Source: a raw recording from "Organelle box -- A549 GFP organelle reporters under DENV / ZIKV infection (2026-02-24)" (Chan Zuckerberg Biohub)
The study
Live A549 human lung adenocarcinoma cells, each well carrying one GFP-tagged organelle marker (MAP4, TOMM70, VPS35, ATG101, RAB11A or PEX3), were imaged in 3D every 6 h on a spinning-disk confocal under four conditions: two uninfected replicate wells, dengue virus and Zika virus. The collection lets organelles be compared with and without infection.

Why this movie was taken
It is one field of an uninfected control well (B6) with the PEX3 reporter; other fields show uninfected, dengue and Zika wells with the same layout and fixed contrast. Left: GFP-PEX3, a marker for peroxisomes, as a maximum projection that may not span the cells' whole depth, shown in grey with gamma 0.7; the brightest parts can saturate. Right: label-free phase, one plane, reconstructed from brightfield. No channel marks nuclei, membranes or infection. Scale 0.352 µm per pixel. Four frames, at 0, 6, 12 and 18 h after the first; cells can move, divide or detach unseen between them. Bleaching, drift and focus are not corrected. The field was not chosen for what it shows and may be uneventful.

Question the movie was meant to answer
In uninfected cells, how do the amount and distribution of the peroxisome signal, and the number and shape of the cells, compare across 18 h?

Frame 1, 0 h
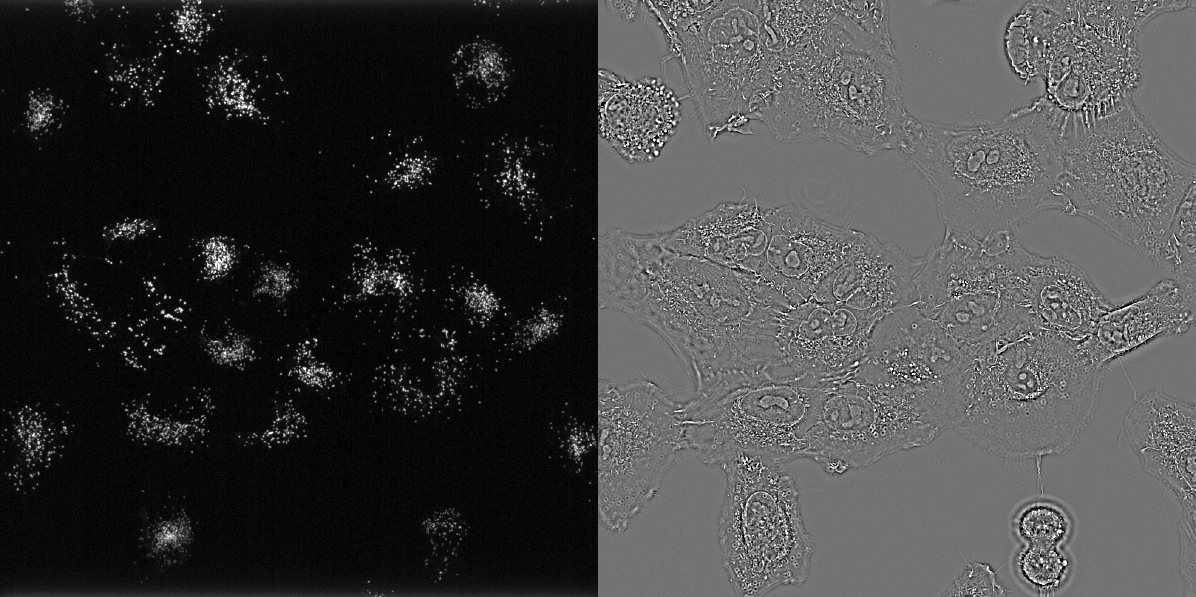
These A549 lung epithelial cells carry GFP on PEX3, a peroxisomal membrane protein that docks PEX19 and its cargo so other membrane proteins can be inserted. Peroxisomes oxidise very-long-chain fatty acids, make ether-lipid precursors and handle hydrogen peroxide. In mammalian cells they multiply by growth and fission or form anew, travel along microtubules, are removed by pexophagy and are shared out at division. They also host MAVS antiviral signalling. In other work dengue and Zika capsid proteins bind PEX19, and capsid expression lowers peroxisome number, though a Zika capsid that cannot bind PEX19 does so too (PMC8874546). This uninfected well shows how much the population varies without virus.

The culture is subconfluent and looks healthy: most cells are flat and spread, with clear nuclei and nucleoli, joined in loose islands with about a third of the field still open. Nearly every cell has many separate PEX3 puncta, as expected for intact peroxisomes rather than cytosolic reporter. Most gather around or beside the nucleus, probably through microtubule-based positioning, but two broad cells, at opposite ends of the central islands, spread them in a loose ring around the nucleus. Brightness and density differ between neighbours, so heterogeneity is already the baseline. Two small rounded cells pressed together are probably finishing division, with faint puncta over both. A separate rounded, granular cell has compact puncta; it could be entering mitosis, poorly attached or stressed.

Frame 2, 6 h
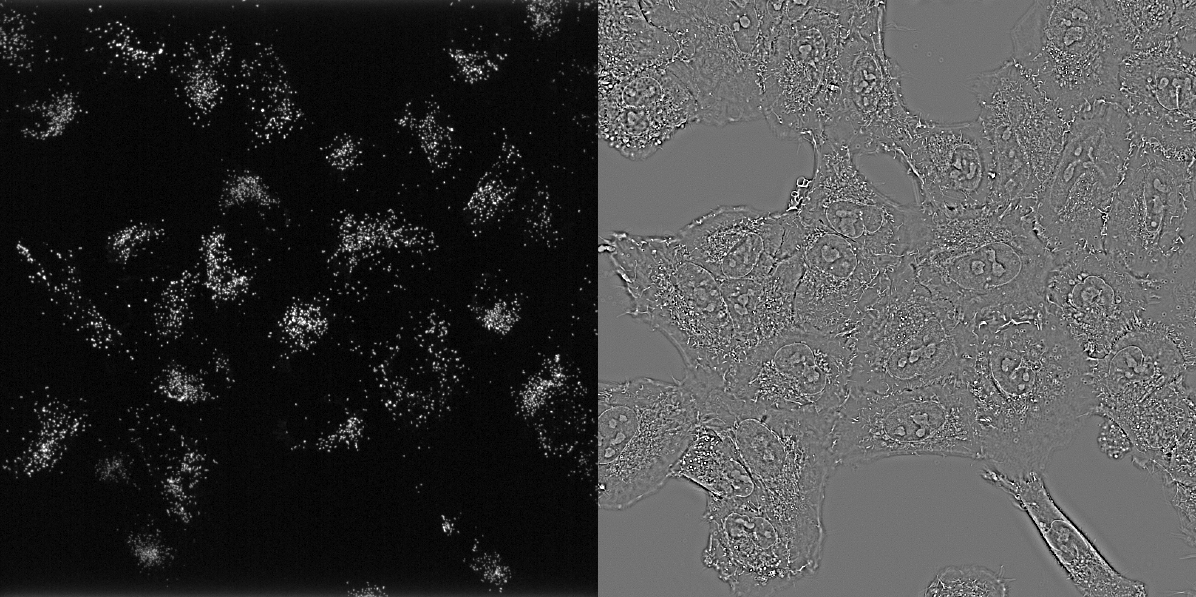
The culture is filling its open space while its peroxisome population stays intact. Cells now cover nearly four fifths of the field, up from about two thirds, and the upper and central islands, which had touched through only a narrow bridge, are joined into a nearly continuous sheet around smaller gaps. Division and migration probably both contribute, but the 6 h gap hides which cells did what. The rounded pair is gone, and an elongated cell now extends from the sheet's edge near its former site; it could be a re-spread daughter or a migrant. Where the rounded granular cell sat, a flatter cell with a clear nucleus now lies, its puncta opened into a crescent. If it is the same cell, it was attaching or recovering rather than dying.

PEX3 still marks separate puncta, and detectable puncta and clusters have both risen by roughly a third, so there is no clear sign of loss or proliferation per cell. Their layout tracks cell shape: juxtanuclear crescents, a loose ring around one large cell's nucleus, and, in the elongated cell, a small compact group on one side of the nucleus and a larger one on the other, with both tips nearly empty, consistent with cytoskeletal repositioning.

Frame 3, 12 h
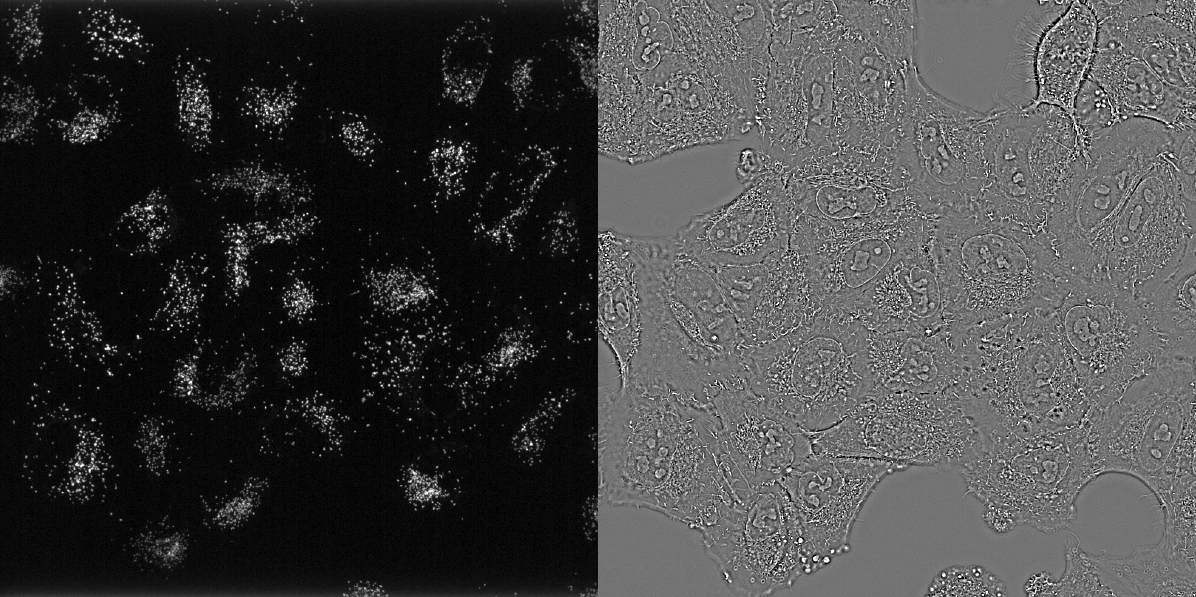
The sheet is closing its gaps through spreading and probably proliferation, without visible loss of peroxisomes. Cells now cover most of the lower notch at the left edge and the small gap inside the upper sheet, while the wider gap above the notch has only narrowed. In the centre, one dense PEX3 cluster at 6 h has given way to two smaller, similarly compact clusters, each in its own small cell. These are probably daughters: together they hold about as many resolvable puncta as the earlier cluster (roughly 86 against 89), shared about 49 to 37. Migration of a neighbour is the alternative, since mitosis itself fell between frames.

The large cell beside them keeps well-separated puncta, but its loose ring is now more irregular, consistent with organelles being repositioned. Near the upper right, a cell has drawn in its body and left fine retraction fibres, with puncta ringing a dark centre, probably its nucleus, and massed at one end; it may be migrating or starting to round for division. The elongated cell has left its former spot, perhaps rejoining the sheet. PEX3 remains punctate, with uneven brightness between cells, so neither peroxisome clearance nor proliferation per cell is evident.

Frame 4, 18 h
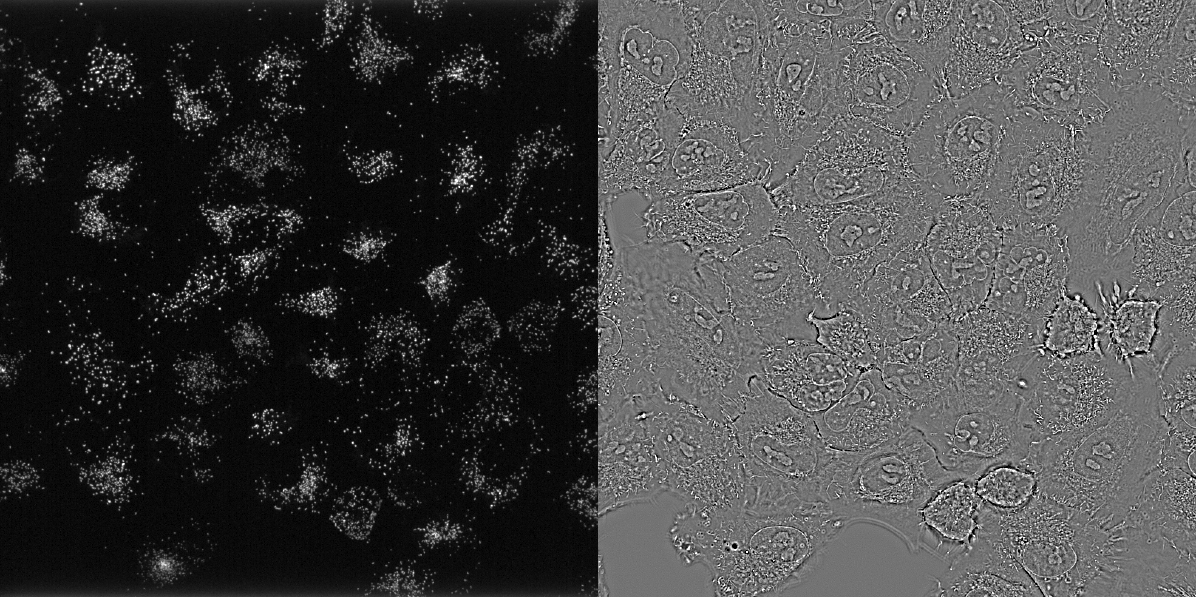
The culture is approaching confluence, with cells over about 95% of the field, and division now clearly contributes. Two pairs of small, rounded neighbours have appeared among the flat cells, one pair bristling with retraction fibres. They are probably daughters just past division and beginning to re-spread, though mitosis itself fell between frames. In three of these cells PEX3 puncta spread across much of the body instead of gathering beside the nucleus. In dividing HEK293 and HeLa cells peroxisomes cluster at the spindle poles and are shared equally (PMC2633614), so these cells have either dispersed such clusters already or never formed them; the 6 h gap cannot say which. One member of the lower pair has much fainter signal, with about a third as many detectable puncta as its neighbour. It may have inherited fewer peroxisomes, but rounded cells are tall and the projection may miss some; the upper pair is nearly even in number.

The two small central cells probably remain separate, each with its own cluster, and one cluster has lengthened. Spread cells have filled the upper gaps, leaving open space mainly along the lower edge.

Across 18 h, detectable puncta rose about 1.9-fold and PEX3 clusters similarly, from about 26 to 50, while puncta stayed discrete, varied between neighbours and became moderately dimmer. Peroxisome production therefore probably kept pace with growth, without obvious clearance.

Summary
A549 cells keep their peroxisomes as a dispersed population that must be positioned, partitioned at division and replenished as the culture grows. At 0 h, flat cells form loose islands over about two thirds of the field, and PEX3 marks discrete puncta, mostly beside nuclei but in loose rings in two broad cells. By 6 h the islands have joined broadly, and puncta form crescents, rings or, in an elongated cell, groups on either side of the nucleus, following cell shape. At 12 h gaps are closing, and one dense central cluster has given way to two smaller ones in neighbouring cells, probably daughters, which together hold about as many puncta. At 18 h the sheet is nearly confluent and contains two pairs of small rounded cells, probably just past division, three of them with puncta scattered through the body. Peroxisomes remain punctate throughout, without obvious clearance. Growth and fission probably replenish them, but neither was resolved at 6 h intervals, and cells entering the field bring their own.

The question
The movie answers this largely for number and layout, and partly for amount. PEX3-positive clusters, a proxy for cells, rise from about 26 at 0 h to about 50 at 18 h, and cell cover from about 67% to 96% of the field, through division and probably also migration. Cells stay mostly flat but pack more tightly; rounded pairs at 0 and 18 h are the main exceptions. Detectable puncta rise about 1.9-fold, so puncta per cluster stay near 60, while distribution stays punctate, mainly juxtanuclear and variable between neighbours in all four frames. Total signal rises only about 1.4-fold, because typical puncta dim by about 17%. Two other uninfected fields, one from another well, also dim by about 10%, so bleaching, focus, incomplete depth or dilution of the reporter could explain it rather than loss. Crowded puncta merge, so true peroxisome number per cell is not settled, and one field cannot define the uninfected range.

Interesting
1. Probable sister cells show scattered, often faint puncta (0 and 18 h), and one member of the lower pair at 18 h has about a third of its neighbour's detectable puncta, whereas the upper pair is nearly even. In HEK293 and HeLa cells peroxisomes cluster at spindle poles and are shared equally (PMC2633614), so scatter soon after division, and any unequal share, would be worth testing in A549. Confidence is moderate for scattering and low for inequality. Full-depth imaging every few minutes with DNA and tubulin labels would test both.

2. Neighbours differ in PEX3 brightness and puncta density throughout. This could reflect peroxisome number, cell-cycle stage or merely reporter expression. The variation is clear but its cause is not. Endogenous PMP70 and catalase staining with a cell-cycle reporter would separate these.

3. A cell near the lower left edge, probably the same one throughout, has hazy signal around a dense focus at 0, 6 and 18 h, looser at 12 h. Dynein may gather peroxisomes near the centrosome, or the haze may be out-of-focus puncta or mistargeted PEX3. Confidence is moderate that the pattern persists and low for its cause. Centrosome labelling, dynein inhibition and a second peroxisomal marker would distinguish these.

